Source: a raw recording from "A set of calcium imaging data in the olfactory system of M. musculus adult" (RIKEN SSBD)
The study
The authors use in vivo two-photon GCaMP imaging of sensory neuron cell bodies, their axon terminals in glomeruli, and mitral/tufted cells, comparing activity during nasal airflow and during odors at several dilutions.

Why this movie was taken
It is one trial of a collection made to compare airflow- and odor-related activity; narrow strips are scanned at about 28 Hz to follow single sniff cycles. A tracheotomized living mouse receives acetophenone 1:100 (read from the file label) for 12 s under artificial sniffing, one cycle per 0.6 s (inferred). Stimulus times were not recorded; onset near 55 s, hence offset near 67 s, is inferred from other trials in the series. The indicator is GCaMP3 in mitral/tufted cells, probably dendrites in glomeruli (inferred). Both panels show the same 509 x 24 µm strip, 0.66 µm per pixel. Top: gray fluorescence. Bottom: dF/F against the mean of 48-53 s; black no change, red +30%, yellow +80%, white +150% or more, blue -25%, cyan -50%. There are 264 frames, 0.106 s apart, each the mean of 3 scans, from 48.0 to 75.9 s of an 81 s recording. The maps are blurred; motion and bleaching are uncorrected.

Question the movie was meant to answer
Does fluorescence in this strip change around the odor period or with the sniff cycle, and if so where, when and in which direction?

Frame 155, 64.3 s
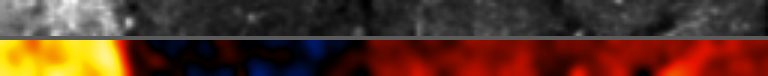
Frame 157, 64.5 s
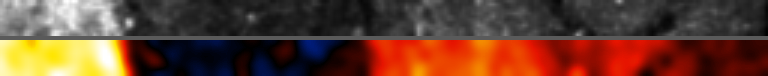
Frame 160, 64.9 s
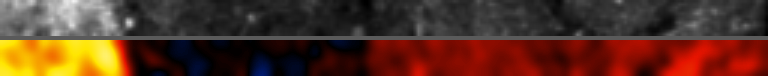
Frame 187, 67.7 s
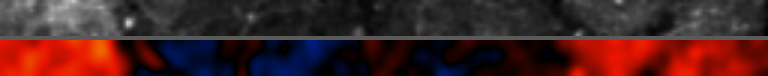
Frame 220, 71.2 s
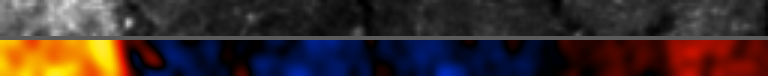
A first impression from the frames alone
Two separated glomerular territories skip one pulse together at odor end; only one resumes, on the old sniff clock. Seen: both territories pulse every 0.6 s up to 67.0 s and fail together near 67.6 s. The wider one drains to baseline and the bright end to about 22%. The bright end then returns to about 60% by 68.3 s and 80% at 69.4 s, while the wider one stays silent. The 69.4 s peak lies four 0.6 s cycles after the 67.0 s peak, so the pulse clock does not look reset; the first resumed peak may be about one frame late. Inference: a flow or odor break at the valve followed by residual odor would spare the pump's timing. Brief bulb-wide inhibition followed by rebound would look similar. The background gives no reason for one skipped sniff followed by selective recovery.

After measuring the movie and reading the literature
A glomerulus skips one sniff at odor end
In four of four repeat trials of one odor in one imaged strip of mouse olfactory bulb, a strongly responding patch missed one sniff when a 12-second odor ended and then pulsed with every sniff for about 6 to 8 more seconds, while a second patch stopped; the cause is untested and may simply be how the odor was cut off and lingered.

The cause of this event could not be tested: there is no odor, valve or flow trace, no blank trial and no receptor imaging. What follows separates what is seen from what is inferred.

Seen. Two separated territories, probably glomeruli, pulse with each artificial sniff during acetophenone and fail in the same sniff at odor end. The wide one falls to baseline and keeps only tiny airflow-like pulses. The bright end drops to a low point, resumes one sniff later and pulses to the end of the excerpt. In 4 of 4 trials the bright end has no upward excursion in the missed cycle, against 0.35 or more in all 68 preceding odor cycles examined and 0.20 or more in all 48 later ones. The colour panel agrees in 4 of 4. Motion, repeated frames, three-scan averaging and excerpting do not produce it. The sniff clock is not reset; the first resumed peak falls 2.08-2.12 cycles after the last odor peak.

Two refinements. Onset lies 19.44-19.50 cycles before the last peak in 4 of 4 trials, so odor and sniffing are locked. A nominal 12 s is 20 cycles, so the missed sniff is probably the first one after odor; the puzzle is why the second recovers. The skip is also not empty: the wide territory shows an airflow-sized bump in 4 of 4, the bright end a bump in 3 of 4 and none in the main movie. Air probably still moved, but a last trace of odor could look alike.

Inferred. I favour odor delivery, about 55%: one sniff of clean air, then lingering odor that only the bright end reports. Three measurements weigh against it. Lingering odor should fade steadily, yet drive falls to about 0.5 and returns to about 2. The bright end's earlier onset, which suggested greater sensitivity, shrinks to 0.01-0.05 s when scaled to each territory's own pulse. Its post-odor pulses are nearly as large as those in odor. A step-down undershoot in receptor neurons or bulb remains possible, about 28%. Rebound is less likely, because published OFF patterns oppose ON patterns (PMC13066794); the two right-hand regions behave inconsistently and do not decide.

The nearest opened paper, PMC6397952, reports reduced mitral/tufted firing on the sniff after a concentration decrease, with incomplete recovery. PMC6597857 attributes post-odor transients to incomplete clearance. What is left as new is a near-total one-sniff gap followed by clock-true pulsing. It is counted in four trials of one odor in one strip, and the source paper was not readable, so interest is modest.

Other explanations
1. Step-down undershoot and recovery, about 28%. The concentration drop briefly silences M/T cells or their adapted receptor inputs, then sensitivity returns to residual odor. For: one-sniff timescale; airflow-like bump persists in C in 4 of 4; peaks grow over the first 2-3 resumed sniffs; PMC6397952 reports reduced M/T firing on the sniff after a decrease. Against: in that paper negative-step responses recover incompletely by the next sniff, and here recovery is abrupt. Needs receptor imaging and an odor trace; not available.

2. Pump or flow pause for one cycle, about 8%. For: exactly one cycle lost, clock spared. Against: the bump in C is airflow-sized in 4 of 4. It comes about 0.1 s early and could be a last trace of odor, so this is not excluded.

3. Bulb-wide inhibition and rebound without residual odor, about 8%. For: common timing; OFF activity in M/T glomeruli is known (PMC13066794). Against: published OFF patterns are anticorrelated with ON, whereas here a strong ON territory resumes; B only steps down slightly (-0.02 to -0.06) and stays down. D and E do not decide: D falls in 2 of 4 and rises in 2 of 4, E falls in 1 and rises or stays in 3.

4. Motion, splice, averaging or display artefact, under 1%. Each frame is the mean of 3 scans (0.106 s) and cannot remove one 0.6 s pulse while keeping its neighbours; light smoothing and excerpting cannot either. Averaging does blur latencies below about 0.1 s, so the small lags are soft.

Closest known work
Nearest: PMC6397952 (opened). Mouse M/T spikes report concentration change per sniff, including reduced firing on the sniff after a decrease. Same: single-sniff suppression after a step down. Differs: controlled steps in awake mice, incomplete recovery, no odor end followed by resumed pulsing. Left as new: a near-total one-sniff gap at odor end in a glomerular territory, followed by clock-true pulsing.

PMC6597857 (opened): artificial inhalation, two-photon imaging; small post-odor transients attributed to incomplete clearance. Same: post-odor inhalation response in a similar preparation. Differs: 0.25 Hz; no skipped inhalation in the passages read.

PMC13066794 (opened): long OFF patterns in M/T glomeruli, anticorrelated with ON. Same: activity seconds after odor. Differs: opposite ON/OFF relation, no sniff resolution in the passages read.

PMC3578271 (opened): OFF and inhibited responses in juxtaglomerular neurons. Same: offset events near glomeruli. Differs: other cells, no skipped cycle.

PMC3610170 (opened): apparent offset responses in awake mice follow sniff bursts. Differs: here the clock is fixed.

PMC3027679 (opened): nasal flow changes bulb activity; background only.

PMC5719977, PMC8127944, PMC4585128 (opened): no skipped sniff in the passages returned.

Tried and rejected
Repeated or spliced frames: smallest mean frame difference 3.4 gray levels. Motion: no consistent gap-specific shift (a first attempt in a check failed). Local effect within A: rejected. Clock reset: rejected. Steady washout: does not fit. Pump pause: disfavoured by the airflow-sized bump in C, not excluded. A sensitivity advantage of A from onset time: mostly an effect of the fixed threshold. A bump in both territories in every trial: not so, absent in A in the main movie. A dip in D and E: inconsistent. A gap that moves with sniff phase: not testable, onset is locked to the sniff. A check failed and was rerun as a check.

